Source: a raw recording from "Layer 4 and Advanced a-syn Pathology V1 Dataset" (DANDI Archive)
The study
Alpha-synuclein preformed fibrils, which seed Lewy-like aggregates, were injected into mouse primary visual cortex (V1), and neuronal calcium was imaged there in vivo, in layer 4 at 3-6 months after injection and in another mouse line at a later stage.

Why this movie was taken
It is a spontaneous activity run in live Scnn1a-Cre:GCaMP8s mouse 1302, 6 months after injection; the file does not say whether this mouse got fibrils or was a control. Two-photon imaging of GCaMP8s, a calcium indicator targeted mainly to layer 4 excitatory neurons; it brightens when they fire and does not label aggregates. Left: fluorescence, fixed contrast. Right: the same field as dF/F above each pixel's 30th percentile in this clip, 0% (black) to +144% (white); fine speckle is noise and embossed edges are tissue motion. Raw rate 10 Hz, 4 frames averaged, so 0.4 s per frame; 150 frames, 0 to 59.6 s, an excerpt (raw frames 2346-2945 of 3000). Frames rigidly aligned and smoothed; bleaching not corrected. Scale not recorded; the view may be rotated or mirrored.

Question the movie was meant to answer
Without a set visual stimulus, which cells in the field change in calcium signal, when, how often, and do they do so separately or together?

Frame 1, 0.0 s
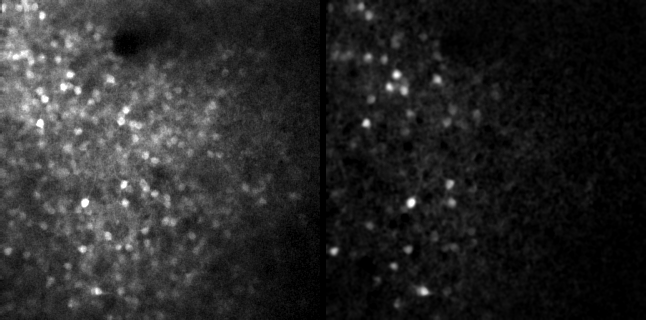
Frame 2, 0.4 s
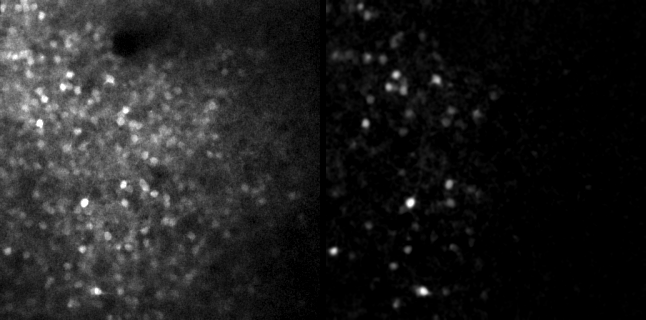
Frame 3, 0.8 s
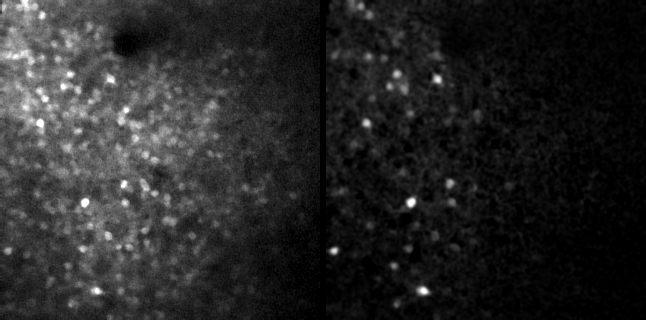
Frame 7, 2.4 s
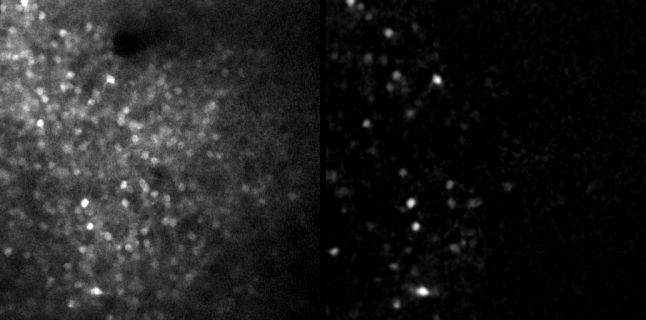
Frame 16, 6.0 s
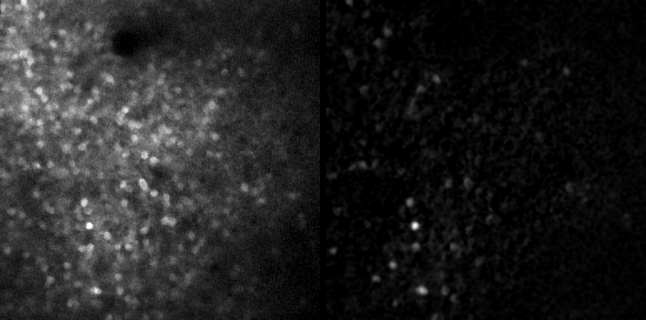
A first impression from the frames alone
The opening trio, the later saturated touching pair and a cell of the 30 s event may share members. By position, the arc at 8.4-10.0 s covers the trio's two lower sites plus a new cell between them, and the saturated touching pair appears to be one old trio member and that new cell. The isolated cell and the weaker soma near the trio are raised again at 8.4-9.2 s. At 30.4 s, the two bright neighbouring somata match the weaker soma and the other lower trio site, and that trio site flares again at 52.4 s. The third trio member is not clearly among these returns. Inference: partial reactivation of a local pool with changing members, rather than a succession of unrelated clusters. It is separate from the distant ensemble, although both show activity near 0 and 30 s.

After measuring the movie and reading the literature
Neighbouring cortical cells re-fire in changing combinations
In one minute of spontaneous activity in mouse visual cortex, five of six followed neighbouring neurons clearly lit up in more than one bout with partly different partners, but leaving out a bout already under way when the clip began, they were no more of a team than equally active neighbours elsewhere.

The first reader traced the cells correctly. Five of six followed somata are raised in two or more bouts; the new cell of the arc has one clear bout. Fits place the recurring sites within about 1 px of earlier positions, against 7 px between the closest somata and at most 0.5 px of residual motion. The saturated touching pair is the left trio cell plus the new cell. The right trio cell is lit at 0, 8.8, 30.4 and 52.4 s; the weaker soma at 0, 8.4 and 30.4 s. The top trio cell is absent at 8.4-10.8 s and returns weakly near 48-50 s.

Is this a distinct pool? The direct tests say not clearly. The named cells' traces correlate no better than distance-matched sets, in the clipped left panel (p 0.10-0.23) or the less-clipped right panel (p 0.16-0.34). If the opening bout, already under way when the clip began, is left out, only 3 of 15 pairs repeat, against 1.9 for equally compact sets of active cells (p 0.40), and the field-wide neighbour excess is lost (p 0.15). A stricter event threshold removes significance.

There is nevertheless shared membership beyond independent firing. With the opening bout, 10 of 15 pairs repeat against 2.7 (p 0.017), though these cells were hand-picked. Shuffles that keep each cell's and each time bin's event count give 13.8 repeated near pairs; 29 are seen. A search over the whole field for the densest spot peaks here (7 against 3.0, p 0.015), and does so without the opening bin. But that null contains no ordinary fall of correlation with distance, which this field shows.

Part of the excess is not local: distant pairs also repeat too often (136 against 97.7), bouts lie near field-wide changes at 6.4 and 27-29 s, and distant cells also start at 0, 30 and 52 s. The reader's separation from the distant ensemble is therefore not shown.

The neighbour excess occurs in 4 of 4 other movies at 3.2 s bins but 2 of 4 at 2 s bins; a single significant spot in 0 of 4. Published V1 work reports distance-dependent spontaneous correlation (PMC4338011) and recurring ensembles with core and rotating members (PMC8376248). Only a layer 4 example is left as new.

Seen: the same neighbours return in changing combinations. Inferred: ordinary local co-activity, timed partly by field-wide state. Untested: wiring, shared input, behaviour, fibril effect (injection status unknown) and persistence beyond this minute.

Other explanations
1. Optical mixing, neuropil or motion (about 7%). For: T2 and N touch; N's weak 0 s signal is lost with full neuropil subtraction. Against: resolved centroids and different time courses; shuffle and scan count only pairs at least 10 px apart; survives neuropil factor 1.0; motion at most 0.5 px.
2. Field-wide state recruiting excitable cells, with no local grouping (about 13%). For: large frame changes at 6.4 and 26.8-28.8 s; mean cell trace follows neuropil at r 0.86; distant pairs repeat in excess; distant cells also start at 0, 30 and 52 s, so 'separate from the distant ensemble' is not shown. Against: the shuffles fix each bin's field count, and the near excess is proportionally larger (22 against 10.0, distant 136 against 97.7). No behaviour record, so not decidable.
3. Chance plus post hoc choice (about 5%). For: correlation tests negative; stricter threshold not significant. Against: place-corrected scan p 0.015.
4. A special or pathology-related pool: see novel case.

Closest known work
Nearest: PMC8376248 (passages opened): ensembles of layer 2/3 neurons in awake mouse visual cortex recur in spontaneous activity with core members kept and others rotating. Same: partial, changing membership without a stimulus. Different: layer 2/3, 5 min sessions over weeks, no fibrils. Left as new: only a single layer 4 example, with no new principle.
PMC4338011 (passages opened): spontaneous pairwise correlation in mouse V1 falls with distance. Same: local excess. Different: pairwise, awake versus isoflurane.
PMC8643497 (passages opened): striatal fibril seeding, layer 2/3 of S1; spontaneous activity raised, pairwise correlation raised during whisking but not at rest. Same: fibril model and calcium imaging. Different: area, layer, seeding site; passages opened show no local reactivation result.
PMC4974656 (search opening only): weak spatial clustering of tuning in mouse V1; not spontaneous recurrence.

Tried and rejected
Rejected: identity error or drift (centroids within about 1 px); neuropil bleed as sole cause; repeated frames (minimum frame difference 6.1).
Came out against a distinct pool: trace correlation versus distance-matched sets in both panels; event repeats versus active compact sets without the opening bin (p 0.22, 0.40); field-wide neighbour excess without it (p 0.15 and 0.19); threshold 0.3; compact-spot scan in other movies, 0 of 4; distant excess.
Could not be run: following the cells in the full recording or another session (excerpt only; no matching field), behaviour, injection group.
Processing: averaging 4 frames (0.4 s) and 1.2 px smoothing blur order and touching cells but cannot create returns at separate resolved sites 10 px or more apart. The per-pixel 30th percentile sets amplitude, not site. Excerpting does matter: the opening event is cut off, and much of the statistical excess depends on it. Depth mixing within one optical plane cannot be excluded.
All statistics are post hoc. A check failed on an import.

